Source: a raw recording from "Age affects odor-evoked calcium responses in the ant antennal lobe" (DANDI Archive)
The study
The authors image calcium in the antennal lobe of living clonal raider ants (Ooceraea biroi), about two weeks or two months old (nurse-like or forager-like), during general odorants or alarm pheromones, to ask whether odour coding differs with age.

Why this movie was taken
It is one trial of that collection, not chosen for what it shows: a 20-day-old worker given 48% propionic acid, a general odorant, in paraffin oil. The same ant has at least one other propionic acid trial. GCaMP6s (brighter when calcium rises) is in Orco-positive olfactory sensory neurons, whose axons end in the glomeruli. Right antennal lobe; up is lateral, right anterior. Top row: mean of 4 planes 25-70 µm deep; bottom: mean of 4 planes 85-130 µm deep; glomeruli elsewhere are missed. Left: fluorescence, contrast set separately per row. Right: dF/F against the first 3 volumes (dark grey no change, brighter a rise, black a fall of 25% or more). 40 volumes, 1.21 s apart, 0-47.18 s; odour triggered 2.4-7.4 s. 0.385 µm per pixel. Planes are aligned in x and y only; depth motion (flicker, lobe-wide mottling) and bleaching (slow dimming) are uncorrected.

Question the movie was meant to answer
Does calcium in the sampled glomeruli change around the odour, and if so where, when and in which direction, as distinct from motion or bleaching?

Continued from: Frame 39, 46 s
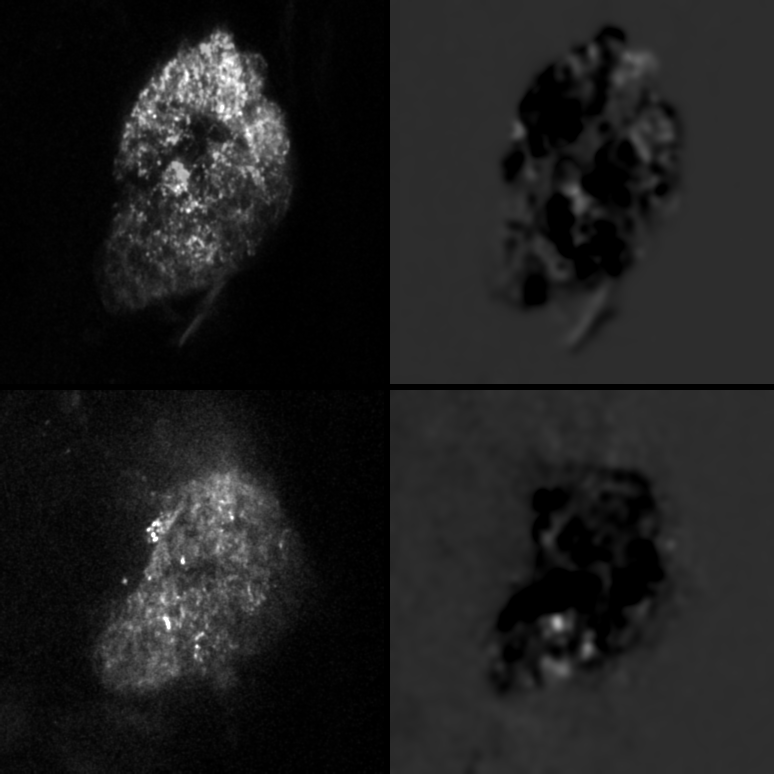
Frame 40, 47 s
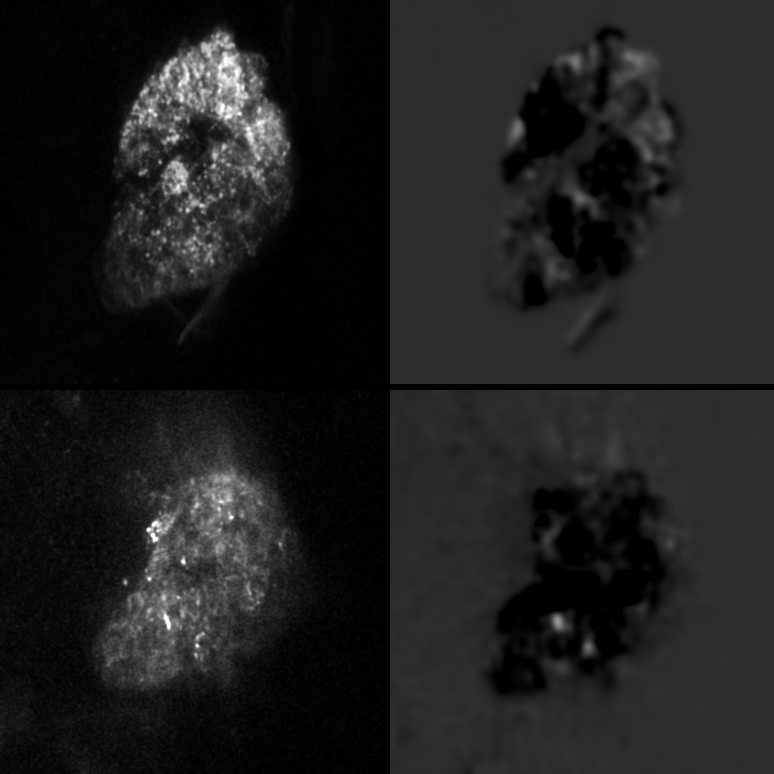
The sensory terminals end the trial without a strong calcium rise that follows the odour closely. In the last volume the medial-posterior glomerulus loses most of its deep rise, falling from about 26% to 4%, while neighbouring neuropil at the medial-posterior corner darkens; so fast a loss looks like movement. The bright shallow glomerulus behind the central gap keeps its structure, so the shift is not shared by the whole lobe. The rod stays bright, as does the string of puncta just anterior to it, so their rises come from compact structures rather than filled glomeruli.

Over the whole trial, the main change is down. The falls began during the odour, were deepest in the shallow planes around 12-18 s and partly recovered there, while the deep ones lasted. The preserved axon grain at 12 s makes suppressed calcium, or another true dimming of GCaMP6s, the better reading of the early falls; later, a growing depth offset and slow bleaching probably help to hold them. Weaker upward changes are the medial-posterior rise and a slow anterior-lateral one that is still about 28% above baseline. Glomeruli outside these planes, and Orco-independent acid-sensing neurons, remain untested.

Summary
Odorants that open receptor–Orco channels make sensory neurons in the antenna fire; calcium then enters their terminals in the antennal lobe, where GCaMP6s brightens. Here the main change is the opposite. At 0 s the terminals are near baseline. During the trigger (2.4–7.4 s) none shows a clear rise; patchy falls appear from about 4-5 s and deepen steadily to 12 s, when the lobe averages 20-23% below baseline. Several are rounded and glomerulus-sized. The axons' fine grain is preserved inside them at 12 s, so the same terminals dim in place. The shallow falls partly recover from about 18 s; the deep ones last. A medial-posterior glomerulus brightens from about 10 s, fluctuates with movement and is mostly lost by 47 s, and a shallow anterior-lateral patch rises slowly from about 20 s. The shallow lobe jerks about 6 µm at 39 s and springs back by 40 s. Suppressed calcium is the likeliest reading of the early falls; depth drift and bleaching add to the later ones.

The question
Largely yes for fluorescence, only probably for calcium. Falls start at 5–7 s, anterior to the central gap, posterior-laterally and medially in the shallow planes and across the middle of the deep lobe, and outlast the odour (12, 30 and 47 s). This ant's other propionic acid trial repeats their sites and timing closely (shallow maps correlate at about 0.7-0.85 from 12 to 36 s); its ethanol trial does not (near 0.1), dimming only slowly, to about 20% by the end. So they go with propionic acid and are neither bleaching nor chance drift; a movement repeated with each acid trial is hard to exclude, but preserved axon grain argues against it at 12 s. The medial-posterior rise also recurs in the second acid trial and not with ethanol, so it is a credible late excitation, though its size varies with movement. The 39 s frame shows that motion alone can create strong rises and falls. No fast, strong excitation is evident in the sampled planes; unsampled glomeruli and Orco-independent neurons remain open.

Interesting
1. Propionic acid repeatedly dims glomerulus-sized groups of terminals. Reduced receptor activity at the antenna (seen with some odorants in Drosophila, PMC5676773) or GABAergic inhibition of terminals (PMC4994068) could do this. So could acid itself, since a related GCaMP is pH-sensitive in the biological range (PMC8660884). Confidence is moderate that the link to the acid is real, low for the mechanism. A calcium-insensitive, pH-sensitive reporter in the same axons, a non-acid odorant of similar volatility, and GABA-receptor block would separate these.

2. Some glomeruli look ring-like in certain planes, clearest at 39 s, where one behind the gap turns hollow. Sensory axons may be concentrated in the rind, leaving the core to other neurons. Confidence is moderate for the rings, lower for this wiring. High-resolution stacks with sensory axons and projection neurons labelled separately would test it.

3. The shallow lobe jerks and recovers within about two volumes, some 32 s after the trigger ended. The same ant's other acid trial has a similar jerk at 39–40 s and another ant's acid trial at about 34-35 s, but a third ant's acid trial and the ethanol and alarm pheromone trials have none. Muscle contraction or struggling is plausible; a link to the acid is a low-confidence guess from few trials. Filming the ant across odour and solvent trials would test it.

